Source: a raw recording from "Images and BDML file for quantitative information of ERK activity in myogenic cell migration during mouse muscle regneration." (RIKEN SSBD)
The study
Hindlimb muscle of live mice was injured with cardiotoxin and imaged by two-photon microscopy, with Pax7-lineage myogenic cells carrying either a nuclear ERK biosensor or a Fucci cell-cycle reporter. At 3 days after injury, mice were imaged before and after injection of DMSO, a MEK inhibitor or a CDK inhibitor.

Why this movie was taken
It is one recording from the inhibitor series, in an R26R-EKAREV/Pax7-CreERT2 mouse after intravenous roscovitine (CDK1/2 inhibitor, 0.05 mg/kg, per the file name). The injection is not shown and the time since it is unknown. Green: nuclei of satellite cells and their progeny (EKAREV-NLS, CFP and FRET summed, so brightness does not report ERK activity). Magenta: tdKeima in non-recombined cells, mainly myofibres. Either colour may include autofluorescence or bleed-through. Four frames at 0, 5, 10 and 15 min, excerpted from a longer session; 0.795 µm per pixel. Each frame projects an 80 µm z-stack (green maximum, magenta mean). Sideways drift was corrected; depth drift and tissue deformation remain, so nuclei can fade, appear or shift together.

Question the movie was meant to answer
How do the positions and shapes of myogenic nuclei in regenerating muscle behave over time after CDK1/2 inhibitor injection?

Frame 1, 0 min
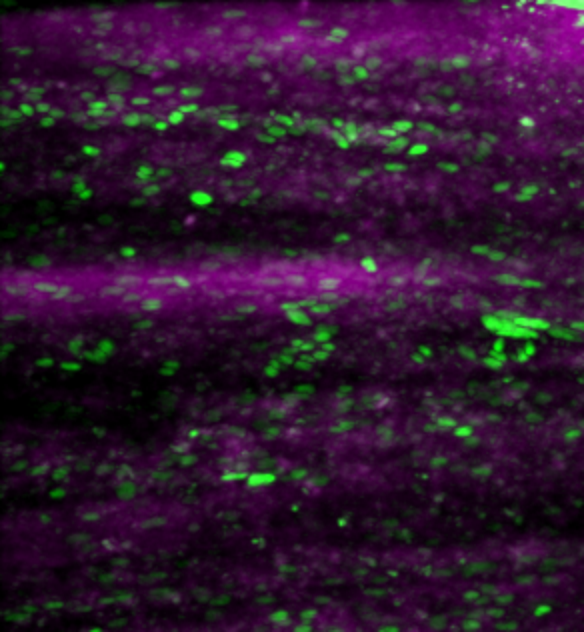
Muscle is rebuilding itself here from its own stem cells. Satellite cells normally lie quiescent between a myofibre and its basal lamina; when cardiotoxin kills fibres, they activate, divide, migrate and differentiate into myocytes that fuse into new fibres. In other work, matrix remnants of dead fibres ("ghost fibres") guide these cells, which move and divide both ways along the remnant's long axis (PMC11106391). EKAREV-NLS marks the nuclei of Pax7-lineage cells, and tdKeima marks non-recombined tissue, mainly fibres. Roscovitine blocks CDK1/2, which drive S phase and mitosis, so the recording asks whether myogenic cells still move and hold their shape when cycling is inhibited.

At 3 days, the myogenic population is already abundant. Roughly three quarters of nuclei lie within 30° of the fibre axis, many oval and lined up in rows, as expected of cells confined by fibres or their remnants. Others are rounder or tilted across the axis. Several tight groups and pairs below the strongest tdKeima band repeat one oblique offset of about 9 µm, so muscle motion during the scan has probably recorded some nuclei more than once; these groups are poor evidence of proliferation or gathering before fusion. The tdKeima signal is strong in a few longitudinal bands, probably surviving fibres, and weak and patchy between them, consistent with fibre loss. Nuclei overlying a band may lie on, above or below it. A single frame cannot show migration or a drug effect.

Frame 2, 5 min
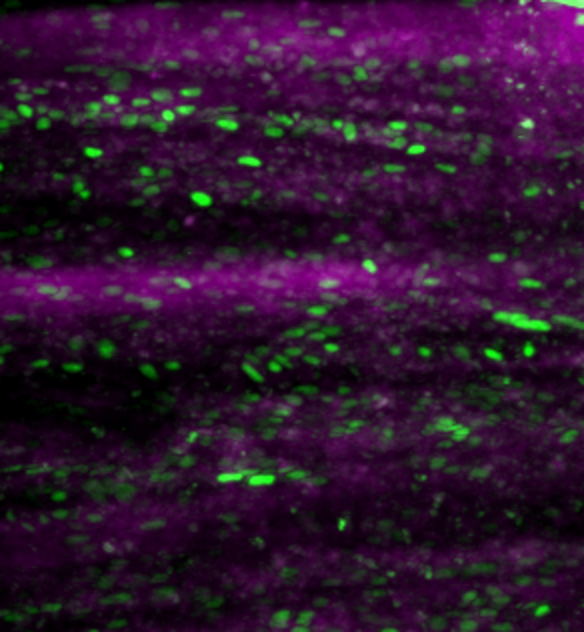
Most of the myogenic population held its place over these 5 min, typically shifting only 1 to 2 µm, while a few nuclei slid along the fibre axis. In live mouse muscle 3 days after cardiotoxin, myogenic cells averaged about 28 µm per hour (PMC12917047), or 2 to 3 µm in this time, so ordinary crawling is only just resolvable. Below the band, in a tdKeima-poor zone, one of two neighbouring nuclei moved about 3 µm away from the other. A bright nucleus well above the band advanced about 12 µm, too far for typical crawling; it looked doubled at 0 min, so part of this is probably motion of the muscle.

The striking change is that several groups and pairs thin out to fewer, cleaner nuclei. The bright cluster below the band becomes a slender row, and several pairs become single nuclei. Cells would not fuse their nuclei or clear this many in minutes; the living muscle more likely jerked during the first stack, with depth drift adding to it. It probably jerked again during this one, because three nuclei below the band now have partners about 19 to 25 µm away along the fibre axis, all on the same side.

No division is clearly visible, but this interval is too short, and lacks a control, to credit roscovitine.

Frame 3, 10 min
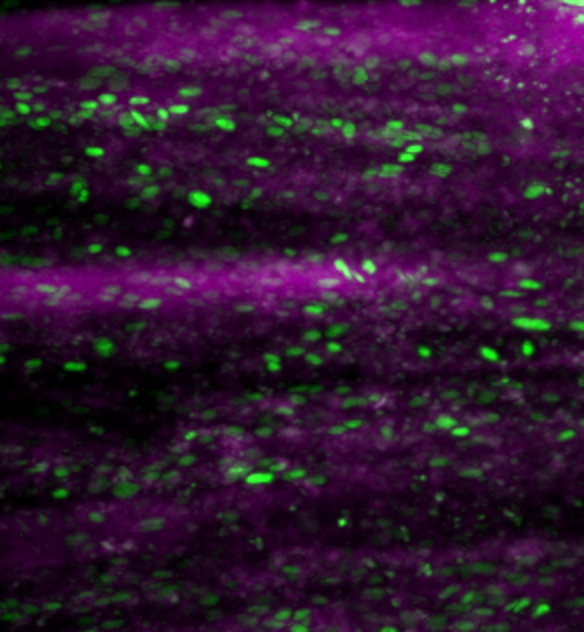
The myogenic population still largely holds its place: many isolated oval nuclei above and below the strongly tdKeima-positive band keep their positions and long axes, so there is no sign of collective migration or general rounding. A few cells keep going. The two neighbouring nuclei in the tdKeima-poor zone below the band draw further apart along the fibre axis, their gap now about 33 µm after 20 µm at the start. The bright nucleus well above the band advances another 7 µm the same way while nearby nuclei stay put; this favours migration, although it is about three times the usual pace.

Beside a tilted nucleus at the band, two slender, bright nuclei appear. Division is unlikely, because the original nucleus is unchanged and an NLS reporter normally disperses when the nuclear envelope breaks down. Farther along the band's edge, another nucleus gains a partner at a similar offset, about 20 µm along the fibre axis, while nuclei above the band become doubled or striped. Together these favour another muscle jerk during scanning, although cells drifting in from another depth could contribute.

The slender row below the band at 5 min now reads as one rod-like nuclear signal about 29 µm long, so the row was probably partly duplicated. Roscovitine's effect remains untested.

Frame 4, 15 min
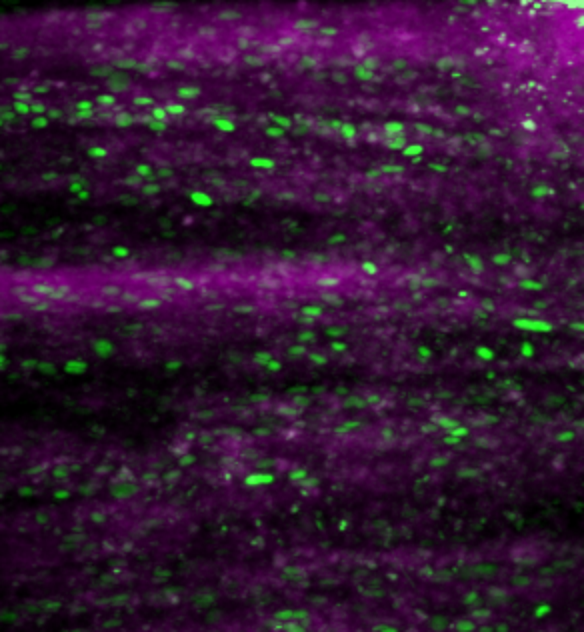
Most of the myogenic population ends these 15 min where it began, but a minority has crept along the fibres. Isolated oval nuclei keep their long axes, so their cells remain aligned, with no general rounding or collapse. About one in seven traceable nuclei shifted steadily along the fibre axis in every interval, typically about 8 µm in all, and they split almost evenly between the two directions. At roughly 30 µm per hour this matches myogenic migration measured in live mouse muscle (PMC12917047), and two-way travel is expected along fibre remnants. The separating pair below the band is now about 37 µm apart, and the bright nucleus well above the band gains another 3 µm.

The two slender nuclei beside the tilted nucleus at the band are gone while that nucleus stays; the partner farther along the edge vanishes too, and striped nuclei above the band become single and slender. This reversal strengthens the muscle-jerk explanation over division or cell arrival. A tilted nucleus appears near the band's fading end, and small bright bodies become commoner there and in the lower tissue, probably through motion or depth drift, though cells entering the volume or debris are possible.

Uninjected recordings from the same series show similar typical shifts, 1 to 2 µm per 5 min, so this stillness is not evidence that roscovitine slowed the cells.

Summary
After cardiotoxin kills fibres, Pax7-lineage satellite cells activate, multiply, migrate along fibres or their remnants, and fuse to rebuild muscle. EKAREV-NLS marks their nuclei; tdKeima marks mainly non-recombined fibres. At 0 min the myogenic population was abundant, with many oval nuclei aligned along the fibre axis around strongly tdKeima-positive, probably surviving, fibres. From 0 to 15 min most identifiable nuclei kept their shape and alignment, and hardly moved: the median shift over the whole recording was about 2 µm. A minority, about one in seven of those traceable through all four frames, moved steadily along the fibre axis, typically 8 µm in 15 min (about 30 µm per hour), in both directions in nearly equal numbers. This pace matches live mouse muscle 3 days after injury (28.5 µm per hour, PMC12917047), so slow migration along fibre tracks is the likelier cause, although sliding between tissue depths is not excluded. One bright nucleus above the band advanced about 22 µm in total, in steps of roughly 12, 7 and 3 µm. Clusters and pairs that thinned at 5 min, partners seen only at 5 min, and slender nuclei that appeared at 10 min and vanished at 15 min, are best explained by muscle jerks during scanning. No division or fusion was convincingly visible.

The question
The movie answers it partly. During these 15 min of the roscovitine recording, most traceable myogenic nuclei stayed oval, aligned with the fibres and near their starting places, while some shifted by about 6 to 13 µm along the fibre axis and one by about 22 µm. Duplicated nuclei confuse all of 0 to 10 min locally, so steady shifts seen in every interval are the most reliable. General rounding, collapse or collective migration did not occur. Uninjected recordings from the same series show similar typical shifts per 5 min and no larger a share of steady movers (about 5 to 10%), so nothing here shows that the cells were slowed. Those are other fields, so they cannot rule an effect out: there is no matched pre-injection recording, time since injection is unknown, and depth drift limits tracking. Absence of visible mitosis over 15 min does not demonstrate CDK inhibition.

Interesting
1. Below the band, in a tdKeima-poor zone, two neighbouring nuclei moved apart along the fibre axis, their gap growing in every interval from about 20 to 26, 33 and 37 µm. One did most of the moving, about 13 µm, and the other about 3 µm the opposite way. Cells may travel both ways along the same remnant. Confidence is good for the separation, moderate for migration as its cause. Three-dimensional tracking with labelled basal lamina would separate migration from tissue shear.

2. None of ten tracked nuclei overlying the strongly tdKeima-positive band crept steadily, against 23 of 142 elsewhere. Surviving fibres may hold myogenic cells, or those nuclei may already belong to fibres. Confidence is low: so few were tracked that chance could explain it, shift did not vary with tdKeima strength overall, and depth is unknown. Membrane labelling, and speed measured against distance from intact fibres, would test this.

3. Below the band's fading end, one bright nuclear signal about 30 µm long, roughly twice typical neighbours, persisted at 10 and 15 min. It could be a stretched nucleus or two end to end in a new myotube. Confidence is low; unprojected stacks and myogenin or embryonic myosin staining would help.

